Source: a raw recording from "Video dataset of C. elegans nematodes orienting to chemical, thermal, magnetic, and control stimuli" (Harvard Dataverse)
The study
The authors film groups of wild-type adult C. elegans on agar in chemical, thermal or magnetic gradients and in matching controls, track animal centroids, and compare migration strategies.

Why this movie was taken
It is one of several repeat assays in the chemical condition, collected for tracking; this is the version without track overlay. Nominally 20-30 N2 day-1 adults were placed in a droplet at the centre of a 10 cm square of agar; they can crawl away only once it is absorbed, at an unrecorded time. Diacetyl (0.1%), an attractant, was painted along one plate edge, out of view, 25 min earlier; its direction in the image is unknown. Single low-magnification greyscale view, no fluorescence: worms are small bright curves that merge when clumped and may leave or re-enter. About the central 36 mm is seen, roughly 56 µm/pixel (inferred). 360 frames, 5 s apart, 0 to 29 min 55 s (inferred; no timestamps). Undulations are not resolved. Background subtraction dims static objects, including worms that stay put nearly throughout, and leaves dark halos around clumps. Fixed lines and dark marks are taken as plate features, reflections or pen marks.

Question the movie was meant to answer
How do the worms move from the release point over time, and do their paths show any common direction?

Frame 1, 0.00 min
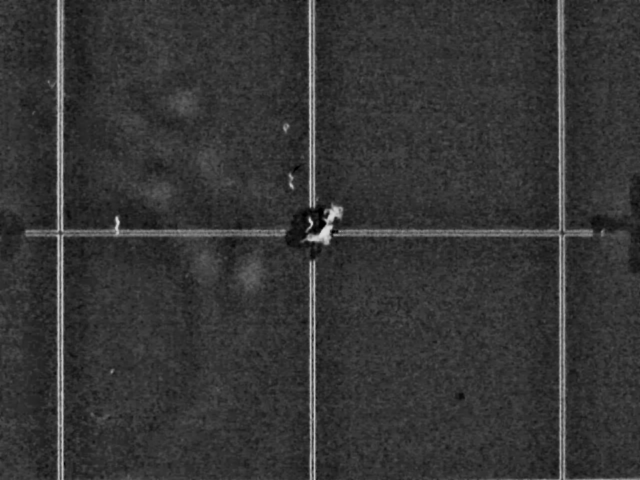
The system is a group of adult C. elegans, each about 1 mm long, crawling by passing body bends along alternately contracting dorsal and ventral muscle. Known from other work, diacetyl binds the receptor ODR-10 in the paired AWA olfactory neurons. Downstream interneurons then use the change in odour over time: worms suppress reversals and sharp turns when concentration rises, turn more when it falls, and also curve gradually toward the source. Chemotaxis is therefore a biased random walk with steering, and the experiment asks whether that bias shows as a shared heading as worms leave the release point.

Most of the visible worms are still at that point, packed into an irregular clump a few body lengths long, with bodies projecting from its edges and one separate worm beside it. The clump cannot be counted, and its dark surround is a subtraction effect, so it does not show whether liquid remains. Dispersal has probably begun: one worm-sized body lies about 3 mm from the clump and another about 11 mm away, a distance covered in a few minutes at typical crawling speeds, although stray placement is possible. A small ring farther out may be a curled worm. With so few outliers and no paths yet, no common direction can be inferred.

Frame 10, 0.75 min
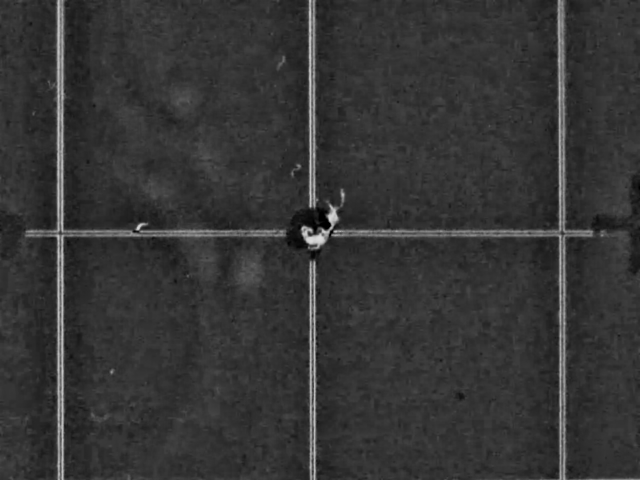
The worms are actively exploring, but most remain at the release point, and none is seen to separate fully from the clump. The clump reshapes from an irregular band into an arc. The single worm beside it merges in, and other bodies repeatedly extend from its edge, one still attached at the end. Crowding and residual liquid may both hold them there, but neither can be tested here.

The outliers differ. The small ring was a curled worm, as guessed: it uncurls and crawls nearly 4 mm farther from the clump. The worm nearest the clump changes posture but stays put, so it is dwelling. The most distant worm coils tightly, perhaps in an omega turn, then crawls off obliquely at about 0.2–0.3 mm/s before doubling back, ending only about 1 mm from its start. Whether it reversed or turned is unresolved.

Such reorientation fits local search, or a response to falling odour, which AWA signalling can trigger. Three worms with different behaviours give no common heading.

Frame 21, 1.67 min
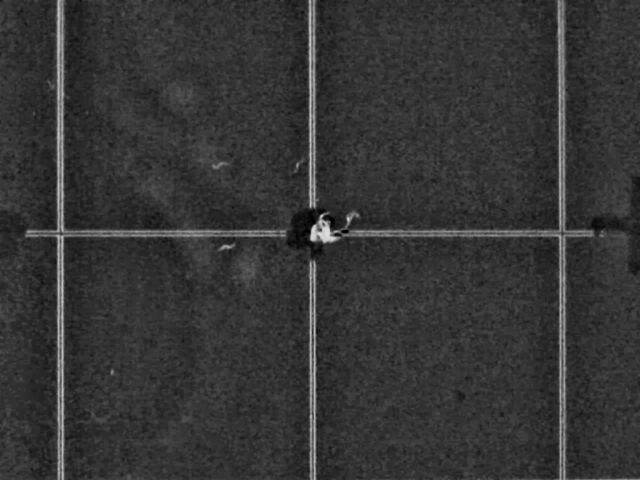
One worm has now left the release point in view. The body projecting from the clump separates, curves past the dwelling worm, coils tightly about 6–7 mm out, then runs off along a sharply changed heading. This coil-and-turn is probably an omega turn; in other work, head and neck motor neurons including RIV and SMD drive the deep bend, usually ventral.

The most distant worm, which had just doubled back, keeps coming in: it crawls to within about 2 mm of the clump at roughly 0.22 mm/s, turns sharply and crawls away again. The worm that had uncurled lingers about 9.5 mm out for half a minute, then runs over the nearest image edge and leaves the view. The dwelling worm still only changes posture.

Most worms remain in the clump, which keeps reshaping with bodies extending from its edge. Runs broken by turns fit both odour-biased reorientation and the local search typical after food removal. All outliers lie on one side of the plate, but their headings differ, so no shared direction is established.

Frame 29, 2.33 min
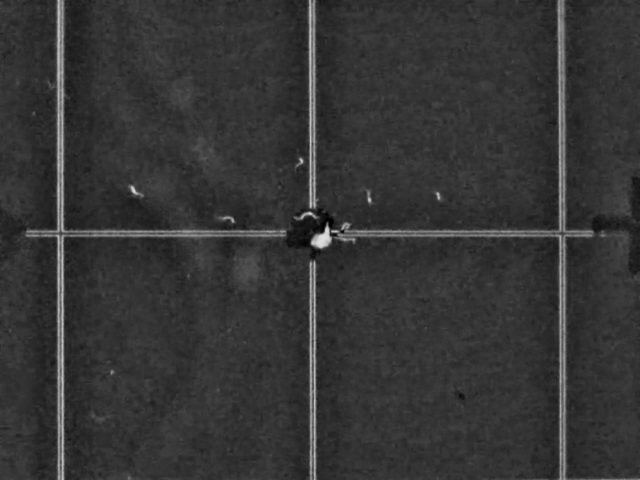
Dispersal from the release point is speeding up, and worms are now leaving in more than one direction. The body that projected from the clump separates and curves outward to about 7 mm away, at up to roughly 0.3 mm/s. A second worm detaches after it but stays nearer the clump. Both are on the opposite side from the two earlier roaming worms, so the one-sidedness noted before probably reflected which few worms escaped first. Three or so more bodies now lie free or nearly free at the margin of a smaller, compact clump, consistent with the liquid no longer restraining them, although the film itself is not visible.

Of the earlier pair, one coils and then runs outward, while the other doubles back toward the clump; their close approach leaves identities slightly uncertain. Such switches probably involve AVA-driven reversal giving way to AVB-promoted forward crawling. The dwelling worm remains. Opposing headings still show no common direction.

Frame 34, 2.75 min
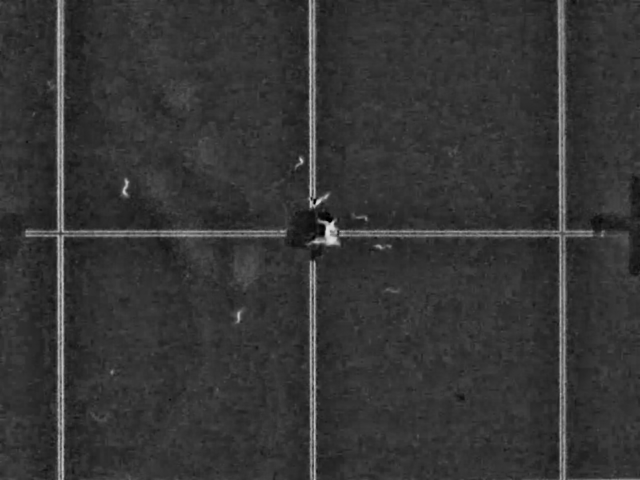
Two worms curve while dispersing rather than making the coil-and-turn reorientations seen earlier. The worm doubling back toward the clump bends progressively aside, passes it at about 2–3 mm and crawls away. The outermost worm on the opposite side arcs round and ends nearer the release point. Both hold about 0.27 mm/s without an obvious pause. Such curves could be steering (in other work, head-bend bias involving AIY, AIZ and SMB), but worms also arc without a gradient. Both end on the same half of the plate with partly similar headings, too few to establish attraction.

Two bodies from the clump's margin are now fully free, about 3–4 mm out. The second worm that had detached turns back and probably lies at the margin, though bodies extending from the clump blur its identity. The clump opens into an irregular shape with projecting bodies, suggesting that its worms are loosening.

The other early roamer hooks tightly and reorients almost in place; the dwelling worm remains.

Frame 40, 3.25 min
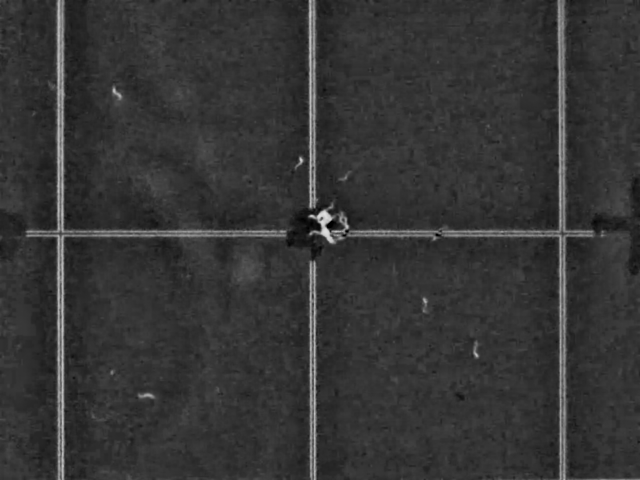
Most free worms are now in runs carrying them well away from the release point, as expected when the forward state, sustained by AVB, outlasts AVA-driven reversal. The early roamer that hooked stays compact for about five seconds, then crawls some 5–6 mm on its new heading. The one that passed the clump covers about 8 mm at 0.27 mm/s, bending gradually through roughly 70°.

On the opposite side, the outermost worm shortens in place, perhaps turning or reversing, then runs outward along an arc. The partial alignment noted before has therefore broken down. Two followers come close, leaving their identities uncertain, then diverge; one slows, so contact may have prompted reorientation.

At the clump, a marginal worm lingers for about 20 seconds before separating, while another body projects from the opposite margin and seems to withdraw. Bodies still loop from a loosened clump, so release remains staggered. The dwelling worm stays. Widely divergent headings argue against a strong shared direction so far, but cannot exclude a weak odour bias.

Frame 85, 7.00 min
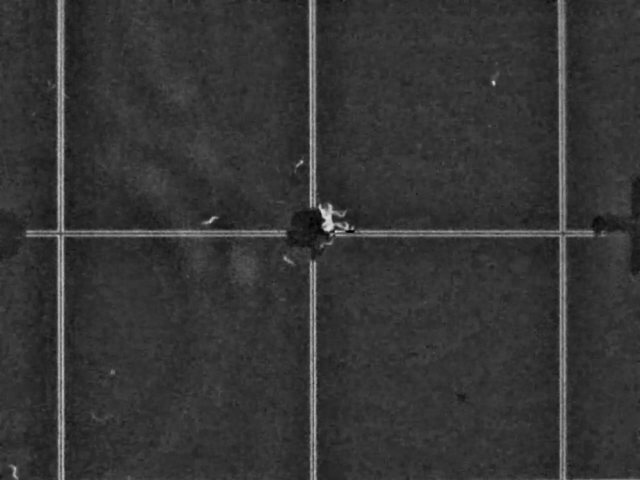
Dispersal comes as a burst and then a lull, so the speed-up noted earlier did not last. The two worms running outward beyond the clump leave across one image edge at about 0.2–0.3 mm/s. Three or more worms spread into the opposite half and soon disappear too. Free worms fall from about seven to one, besides the dweller, then recover to about four: two have just left the clump, and one crawls in across the image edge, so leaving the view is not always a lasting departure.

One roamer zigzags for nearly three minutes before departing. Crawling at about 0.24 mm/s, it comes within about 4.5 mm of the release point, turns aside to beyond 10 mm, doubles back to between 8 and 9 mm, then runs over an edge at about 6.2 min. Such repeated reorientation is typical of local search off food.

The clump keeps reshaping and ends as finger-like projecting bodies. In other work, N2's high-activity NPR-1 receptor suppresses social aggregation, so crowding or residual liquid is likelier than attraction between worms. The dweller remains.

Exits in opposing directions still show no strong common heading; AWA may be sensing only a shallow gradient this far from the source.

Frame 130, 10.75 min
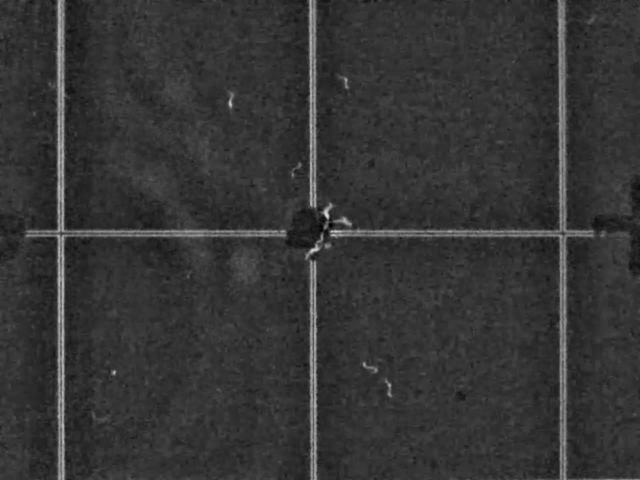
Dispersal resumes in a second wave, and the crowd at the release point is breaking up. From about 7.3 min the dense mass opens, several bodies separate, and free worms reach about 8–10 mm away by about 8.8 min; by about 9.5 min the visible clump has shrunk by roughly two thirds. It briefly looks fuller again, perhaps because worms return or resume moving, then thins to a strand of a few distinguishable bodies. Residual liquid may be releasing its hold, or worms may be disentangling as crowding falls; neither can be seen directly.

Most leavers scatter into the half of the plate toward which clump bodies had been projecting, so their starting posture could explain this bias as well as odour sensing by AWA. Not all movement is outward. Two worms end close together about 9 mm out, but only one has run there, at about 0.3 mm/s, from nearer the release point; the other came in from beyond the image edge and is heading back toward it. Two others lie on the opposite side of the release point, and another ran out of view there, so no single direction dominates.

The dweller changes posture but stays put, even with another worm close by, so it is probably pausing or impaired.

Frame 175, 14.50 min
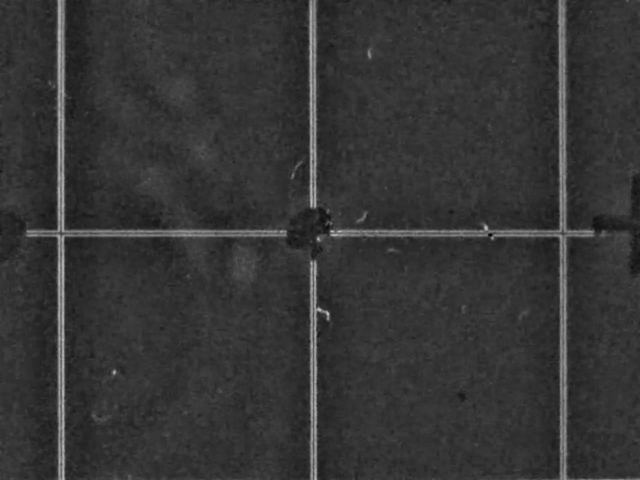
The release point is almost emptied, completing the break-up begun in the second wave. Its interior clears at about 11.5 min, then several worms lie across it again and keep changing posture there for about two minutes. At least one of them crawls back in from outside, so this refilling is partly return. Only a small bright body and faint traces remain by the end, although subtraction could hide a motionless worm. Because these few worms linger after packing has eased, crowding alone no longer explains retention. A damp residue or local search cued by traces at the site could hold them, but neither is visible.

Free worms mix departure with return. One crosses about 9 mm at roughly 0.27 mm/s before leaving view. Of the close pair, one crawls back to the site's margin within about 30 seconds; the other sweeps round into the opposite half and meets a fresh leaver, after which one of these two enters the site and the other loops for about two minutes before leaving view. Another worm cuts across a corner of the view, in over one edge and out over another.

At the end several free worms lie in one half of the plate, but recent exits elsewhere keep any AWA-driven bias unproven. The dweller remains.

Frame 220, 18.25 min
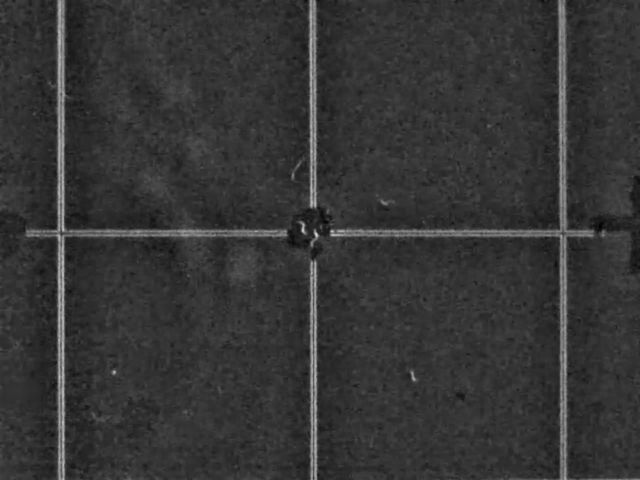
Worms that have left the clump keep roaming locally and repeatedly revisit the release point. Single worms touch its margin or lie across it at about 14.8, 15.3, 16 and 16.6 min, and the site stays empty of visible worms only for just over a minute before two enter from different sides. One of these had left the site about two minutes earlier, wandered some 11 mm into the other half, turned and crawled back past the dweller; the second came in from about 3 mm on the other side. Return is therefore seen directly, and the earlier emptying marked the clump's end, not lasting abandonment. Traces left there might draw them, as indole ascarosides attract hermaphrodites in other work (PMC3254649), but random search would also bring worms back.

At first nearly all free worms occupy one half of the plate. The wanderer then appears in the other half while others gather near the release point, so that bias weakens. Three worms meet about 4 mm from the site and part within about ten seconds, as expected of N2's weak aggregation. A sustained pull from AWA should carry worms steadily outward one way; turning, a shallow gradient or odour adaptation could blunt it.

Two worms touch or closely approach the dweller in passing; it barely responds, strengthening the suspicion that it is impaired.

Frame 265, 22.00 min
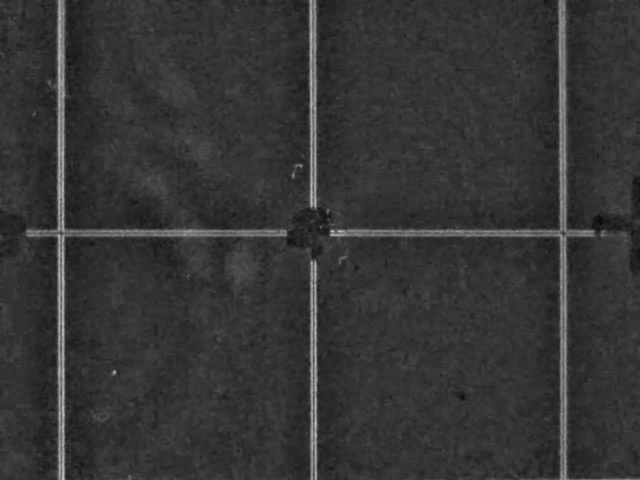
The visible population is thinning to a straggler searching around the release point, as worms keep running out of view. Both worms quit the centre within 35 seconds, and about four free worms, besides the dweller, scatter before dwindling to one. One of the two lingers 2–3 mm from the centre and is back inside it within about 25 seconds, a return seen directly. The same animal, almost certainly, then stays within about 4 mm of the site and lies across it in at least two further spells, near 20.3 and 21 min. Its net progress is only 0.06–0.08 mm/s, but along its path it covers about 0.15–0.2 mm/s, so winding and reorientation, more than idleness, keep it there. In other work, worms off food search locally like this early on, with glutamate from AWC and ASK promoting turns; attraction to residue is an alternative.

The departures mostly share one half but split within it: one worm runs outward toward one corner, others reach a different edge. AWA might contribute a weak bias, but no common heading emerges.

The dweller bends into a hook, so it is not fully paralysed, though it still does not travel.

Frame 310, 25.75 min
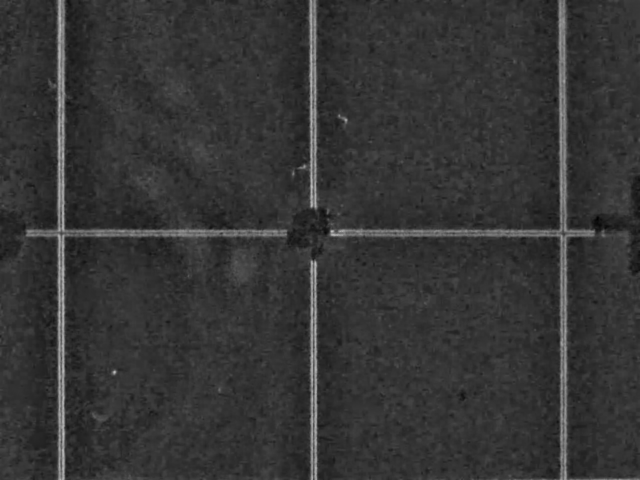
The system is down to one roaming worm, still searching rather than committing to a heading, over a range that widens and contracts. The same straggler, followed almost continuously, contracts into a compact, coiled shape about 4 mm from the release point, possibly an omega turn, then swings round, crosses the edge of the site at about 23 min and runs out to about 8.6 mm. It doubles back to under 5 mm, goes out again beyond 7 mm, comes within about 2 mm of the site at about 25 min, and ends about 6 mm away. Its path speed stays near 0.25 mm/s, so its small net progress comes from repeated reorientation, not from slowing.

In other work, local search usually gives way to longer runs after about 15 minutes off food (PMC4358340), as turns driven by AWC and ASK become rarer, although only about half of individual worms show that switch (PMC12310198). The longer excursions fit it, but the repeated doubling back shows reorientation persists. A strong AWA-driven pull should have kept the worm moving one way, though one animal cannot exclude a weak bias.

The dweller opens its hook by swinging one end, while most of its body stays put.

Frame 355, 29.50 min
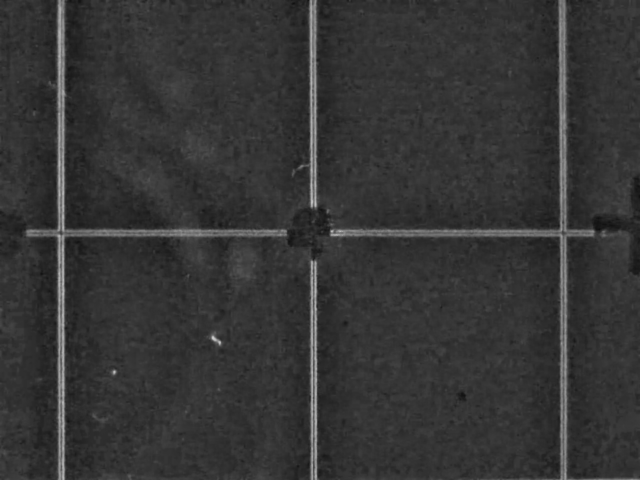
The last roamer returns to searching around and across the release point and only then leaves it, so its range contracts once more. It closes from about 6 mm, meets or nearly touches the dweller at about 26.1 min, stays beside it for some ten seconds and moves off without prompting it to travel. It then crosses the site within seconds. For some two and a half minutes it stays within about 3 mm, crossing the site at least three times (about 26.5, 27.4 and 28.5 min) with tight turns and compact postures between passes; net progress is 0.10–0.14 mm/s, but its path is longer. Such tight looping could reflect turns triggered by a cue left at the site, or persistent local search; neither cue nor neurons are visible.

It finally runs from one side of the site, across its edge, to about 7 mm beyond the other. There it contracts for a few seconds, turns by about a right angle, and ends about 8 mm out, so even this sustained forward run is soon broken. Its outward direction opposes its earlier excursion, so a strong AWA-driven pull remains unsupported. Exits were scattered overall, but a weak bias cannot be excluded with the source unknown. The dweller barely changes.

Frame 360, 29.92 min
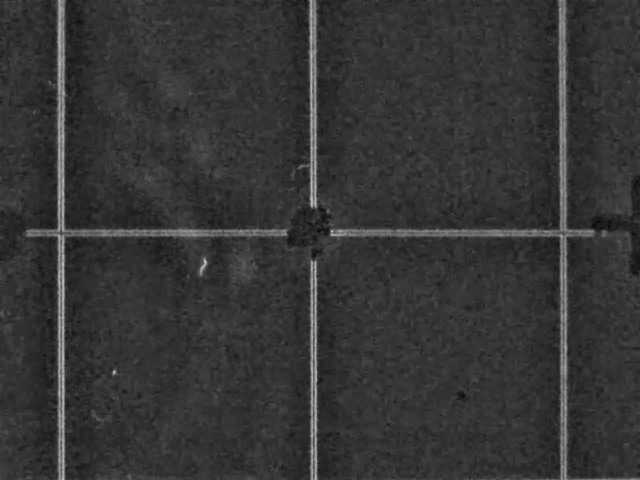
The last roamer reorients yet again, so its short outward leg ends about 8 mm from the release point. The worm stays almost in place for about five seconds, bends, then crawls roughly 4 mm at 0.23–0.29 mm/s on a heading nearly opposite to its last leg, ending about 6.5 mm from the site. No tight coil appears, so a shallow turn or a reversal is likelier than an omega turn. Head and tail are unresolved; a move of about four body lengths is probably forward crawling under AVB drive, but because it runs close beside the outward path a long reversal cannot be excluded. Falling odour sensed by AWA could trigger such a reorientation, but so could spontaneous search off food.

The release point stays empty of visible worms, and the dweller is unchanged. Over the half hour, worms left in staggered waves, scattered at first and later mostly into one half of the plate. Without the position of the diacetyl, that lean cannot be credited to odour.

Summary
Adult worms crawl by alternating dorsal and ventral bends, switching between runs and reorientations. In other work, AWA neurons detect diacetyl through ODR-10, and rising odour suppresses turns while falling odour promotes them. At 0 min most visible worms were packed at the release point, with a few already outside. Between 1.67 and 3.25 min several separated and ran out at about 0.2–0.3 mm/s, some after coiling turns that were probably omega turns. By 7.00 min exits had left few free worms in view. A second wave at about 7.3–9 min broke up the dense clump; it thinned to a strand by 10.75 min, and by 14.50 min the site was almost empty. Worms nevertheless kept coming back, some from beyond the image edge, and two entered the site together just before 18.25 min. From about 19 min one roamer, almost certainly the same animal, searched around and repeatedly across the site, and at 29.92 min it was still changing heading. One dweller about 3–4 mm from the site changed posture but hardly travelled. AVA/AVB control of these switches is inferred, not seen.

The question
The movie answers this partly. It shows the time course well: worms left in staggered waves, mixing runs with sharp turns, gradual arcs and returns (2.33, 8, 11.9 and 18.1 min). Early paths had no clear common direction: worms moved to opposite sides at 2.33 min and left across several edges by 7.00 min. Later paths leaned one way. The half of the plate that held about 43% of free-worm positions in the first five minutes held about 65–70% between 5 and 15 min and 87% between 15 and 20 min, and paths first passing 8 mm after 10 min had a mean resultant length of about 0.6 (0 is scattered, 1 is one shared heading; 16 paths, some repeated animals). This lean need not be chemotaxis. A no-stimulus control in the same dataset leaned at least as strongly (about 0.7), clump posture may set the starting direction, and the late roamer's excursions opposed each other. Deciding would need the source direction, identities kept beyond the view, and several matched controls.

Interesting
1. Release came in waves, with a few worms lingering after packing eased (7.3–14.50 min). Residual liquid, entanglement or local search could hold them. The waves are fairly certain, the cause is not. Film the liquid edge at higher magnification, and compare singly placed worms with groups.

2. Worms returned to the emptied site, and a late straggler crossed it again and again (11.9–28.7 min). This could be prolonged local search or attraction to worm-derived cues; indole ascarosides attract hermaphrodites in other work (PMC3254649). Confident of return, unsure of cause. Track identities continuously without odour, and compare sites conditioned by wild-type worms, by ascaroside-deficient *daf-22* worms, or by buffer alone.

3. The dweller kept changing posture for half an hour without travelling, even when other worms brushed past or stopped beside it (about 17.7, 18 and 26.1 min). It may be injured, stuck or in a prolonged quiescent-like state. Confident that it stayed, unsure why. Prod it, move it to fresh agar and image it closely; recovery of crawling would argue against lasting injury.

